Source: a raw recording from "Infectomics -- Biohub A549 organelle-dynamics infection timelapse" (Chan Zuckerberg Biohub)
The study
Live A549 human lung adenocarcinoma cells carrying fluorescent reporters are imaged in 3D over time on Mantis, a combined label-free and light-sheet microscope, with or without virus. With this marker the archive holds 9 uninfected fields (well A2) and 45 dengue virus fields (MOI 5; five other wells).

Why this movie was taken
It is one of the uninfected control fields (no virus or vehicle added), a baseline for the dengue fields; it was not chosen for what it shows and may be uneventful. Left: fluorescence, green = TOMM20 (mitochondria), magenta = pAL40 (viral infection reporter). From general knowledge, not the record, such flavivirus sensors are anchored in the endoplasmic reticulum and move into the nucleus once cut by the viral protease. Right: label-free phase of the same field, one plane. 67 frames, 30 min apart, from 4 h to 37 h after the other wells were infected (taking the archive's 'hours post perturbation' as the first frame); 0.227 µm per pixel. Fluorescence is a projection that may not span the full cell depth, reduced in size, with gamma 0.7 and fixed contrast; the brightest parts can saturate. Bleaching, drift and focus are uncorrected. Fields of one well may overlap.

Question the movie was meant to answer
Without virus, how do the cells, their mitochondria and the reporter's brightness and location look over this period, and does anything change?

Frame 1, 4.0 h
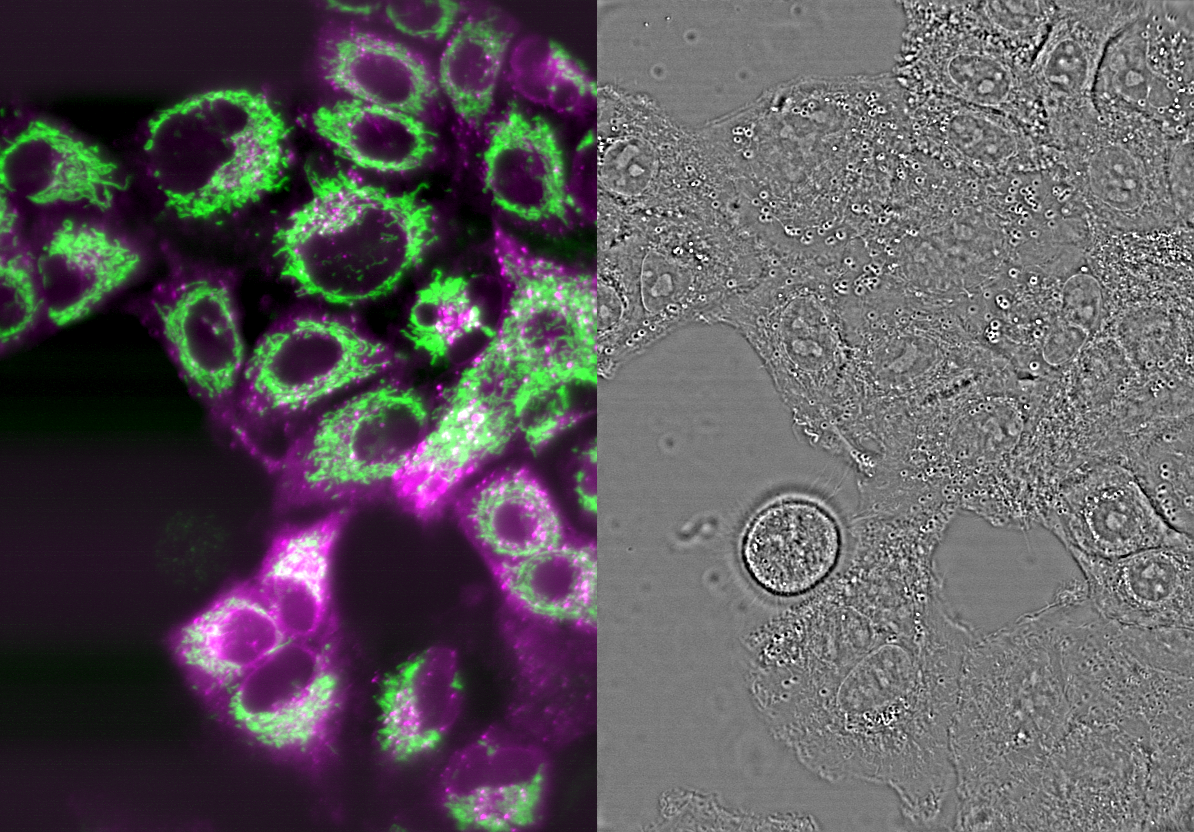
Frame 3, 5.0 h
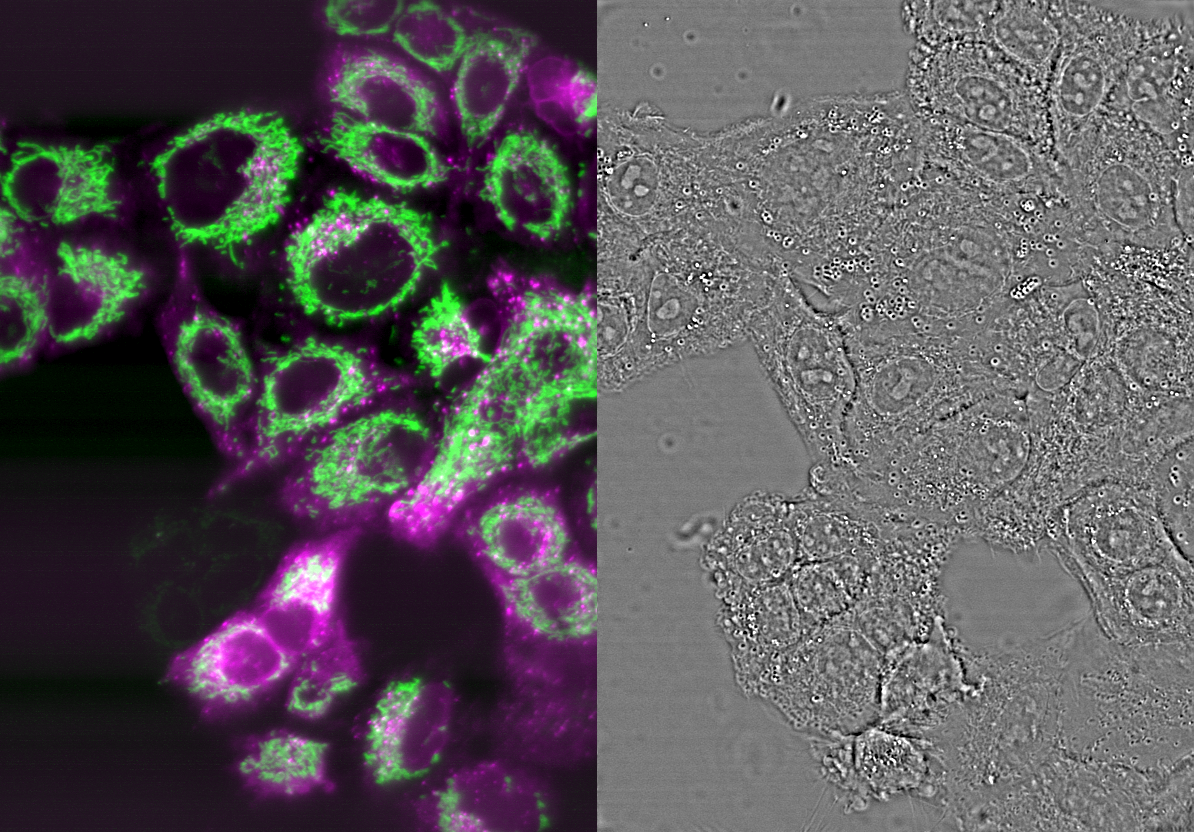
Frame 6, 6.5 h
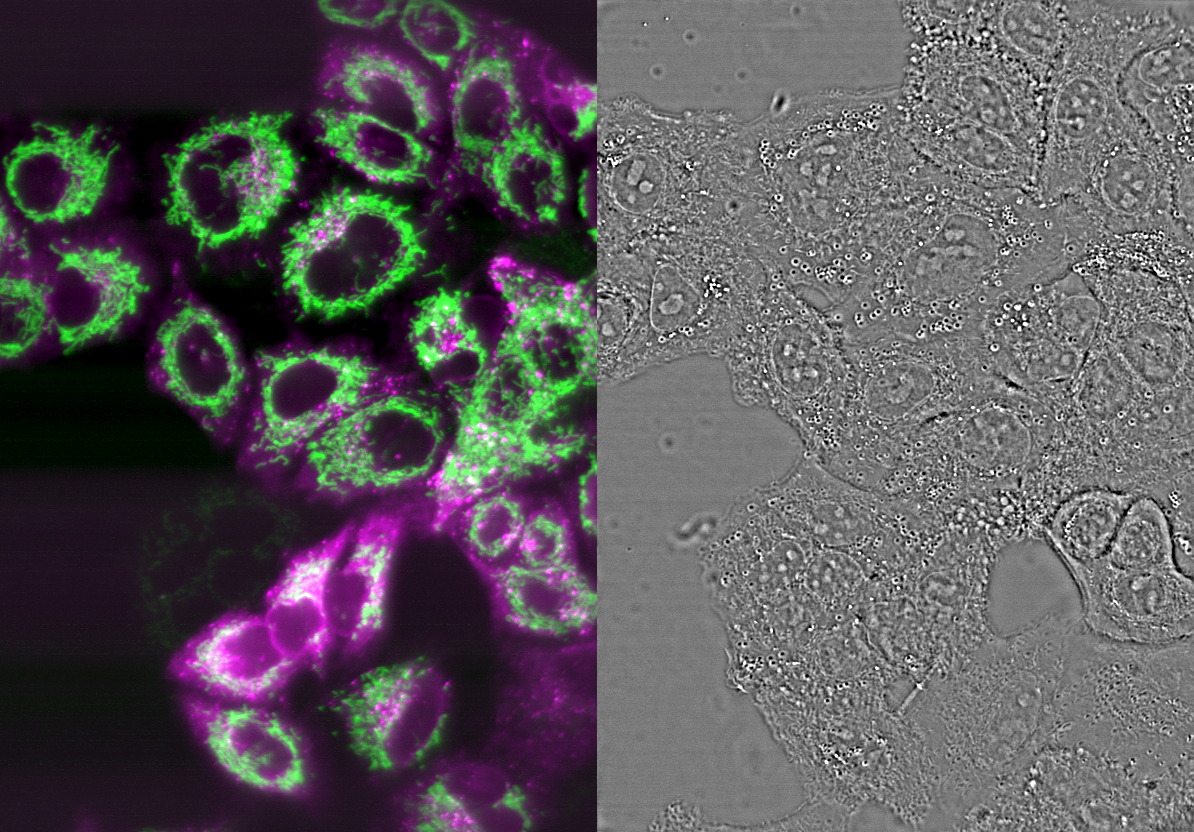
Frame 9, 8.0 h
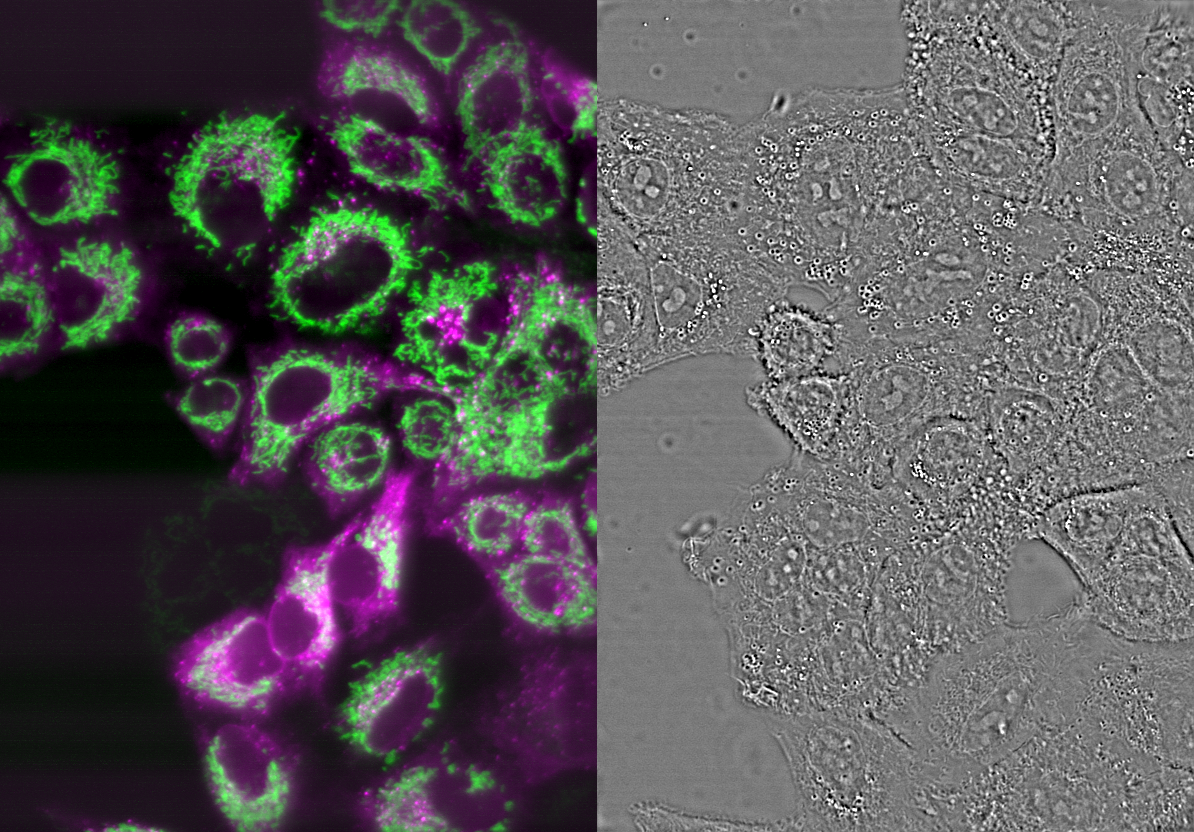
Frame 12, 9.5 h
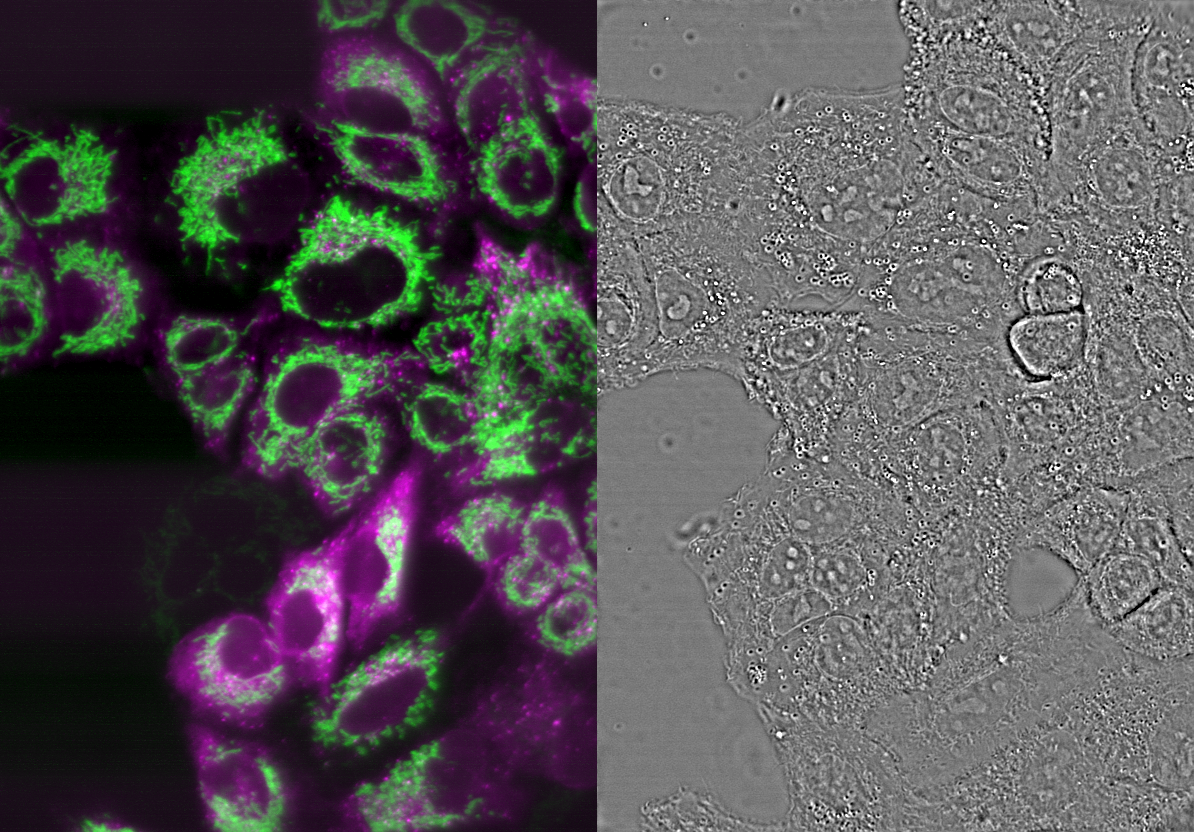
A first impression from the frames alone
Multipolar progeny: one dies about 19 h after division, and the other three are not seen to divide. One mother splits into several lobes at 4.5 h and leaves about four nuclei. One progeny blebs and fragments its mitochondria at 24.0 h. The other three keep nuclei and faint threads and show no visible rounding through 37 h, although other cells nearby divide. Known from other work: multipolar progeny are less viable. The long delay before a solitary death, and survivors that neither die nor visibly divide, make this a compact case of divergent fates from one mitosis. That chromosome imbalance causes it is inference.

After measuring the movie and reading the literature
Four-way division: one offspring dies a day later
In an uninfected culture one cell split four ways; one of its four nuclei was lost in a blebbing death about 19 hours later while the other three stayed without a completed division being seen, as did a daughter of an ordinary division next to it.

What cannot be decided comes first: without membrane, DNA or caspase labels, and in a projection, neither the number of surviving cells, nor the chromosome content, nor the death route, nor any causal link to the multipolar division can be tested. This is one family in one movie.

A single rounded cell beside the left gap, very dim in TOMM20, is in mitosis at the first frame. Thirty minutes later it has four lobes, and by 5.0 h there are four nuclei, each ringed by faint mitochondria. There is no second dim mother, and phase and fluorescence agree, so projection or excerpting did not create the split or the death. Projection can, however, make adjacent cells look joined, and debris lying on a cell look swallowed.

The four nuclei stay together for almost a day. The northern one keeps its own territory, and a line separates it from the western nucleus at frames 18-24. At 23.5 h it is intact; at 24.0 h its territory is a cluster of blebs and fragmented mitochondria, 19 to 19.5 h after the split. One of four nuclei is lost; it was most probably a separate cell.

The other three of four nuclei are present in all inspected frames to 37 h, with one perimeter of dim threads around them. Shared cytoplasm is slightly favoured, but borders at frame 3, later lines between nuclei and changing spacing (12 to 17 and back to 12 µm) speak against it. They are three nuclei, not three demonstrated cells.

The reader contrasts the survivors with nearby cells that divide. An age-matched comparison weakens that: an adjacent cell divided normally at 5.0 h, and one daughter, followed in sampled frames to 37 h, showed no division; the other showed none to 23.5 h. Two cells do not set a norm, but they remove the need for a special explanation. The death may also be background: corpses occur in another control field.

No clear second four-way split was found in 0 of 4 other control fields of this well, by a screen that is not exhaustive.

The record has no paper. The nearest opened paper, PMC12128980, already reports multipolar lung cancer cells whose progeny die, or fail cytokinesis or fuse and persist as multinucleated cells, under CDK2 inhibition. Spontaneous tripolar mitosis with cytokinesis failure (PMC13325660) and high death in multipolar progeny under chemotherapy (PMC11441705) are also known. What is left is one timed, untreated A549 example of divergent fates: modest interest, useful mainly as a reminder that blebbing death occurs in virus-free control wells.

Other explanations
1. W, C and S are fully separate daughters, as the first reader implies: supported by lobes at frame 2, borders at frame 3 and later lines between nuclei; against, the common mitochondrial perimeter. About 45%.
2. One tetranucleate cell losing part of itself: against, blebbing of one nucleus and its territory with the rest intact is hard to reconcile with shared cytoplasm. About 5%.
3. The dying cell came from elsewhere: against, N is visible in the dim network at frame 40 and gone at frame 41, and the dots start in dim-cell territory. Under 5%.
4. Two overlapping ordinary divisions: against, a single round dim cell at frame 1 and no second dim mother. Under 3%.
5. Death unrelated to the multipolar origin (background or light-induced): supported by corpses in another control movie; 1 death cannot decide. About 35%.
6. Slow cycling or crowding explains non-division: supported by 1 of 1 bipolar daughter followed to the end. About 60%.
(5 and 6 concern cause and are not exclusive with 1.)

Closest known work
NEAREST: PMC12128980 (opened, keyword passages): live imaging of lung cancer cells after CDK2 inhibition reports multipolar mitosis followed by death of progeny, or by failed cytokinesis/fusion of progeny into multinucleated cells that persist with less apoptosis; A549 fates are said to be in its Supplemental Figure 1, not viewed. Same: lung cancer cells including A549, and both fates. Differs: drug-induced and population-scored. Left as new: only one untreated A549 family with timing, and the sharing of cytoplasm is not proven here.
PMC13325660 (opened, passages): spontaneous tripolar mitosis, cytokinesis failure giving polyploid cells, viable progeny. Differs: tripolar, sequencing-based.
PMC11441705 (opened, passages): multipolar divisions under chemotherapy associated with at least 50% death in the progeny. Differs: ovarian cells, drugs, centrosome amplification.
PMC2289843 (opened, passages): unequal chromosome content of multipolar daughters, including tetrapolar. Makes imbalance plausible; it does not follow these fates.
PMC6721694 (opened, passages): fates of polyploid cells and multipolar divisions, with untreated controls, in other cell lines.
PMC4891019 and PMC3071733 (not opened, abstracts): cytokinesis regression and multipolar mitosis after chrysotile; the second in lung cancer cells.

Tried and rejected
A first local-contrast detector for rounded cells was unspecific and was dropped; a dark-rim detector with visual review replaced it, itself full of cell edges. Watershed nuclear areas leak at several frames (S at 38 and 44, W/S at 67, C/S at 30), so no growth or ploidy claim is made. N looked largest at frames 12, 20 and 40, which if anything does not favour simple DNA loss in the dying cell, but area is not DNA content. Maximum green in the death area was contaminated by bright neighbours, so no debris brightness course is claimed. The magenta channel could not test separateness, as the dim family has little signal above background. Cells dividing nearby are not a fair comparison for the survivors, as their birth times were unknown; one age-matched bipolar pair was used.

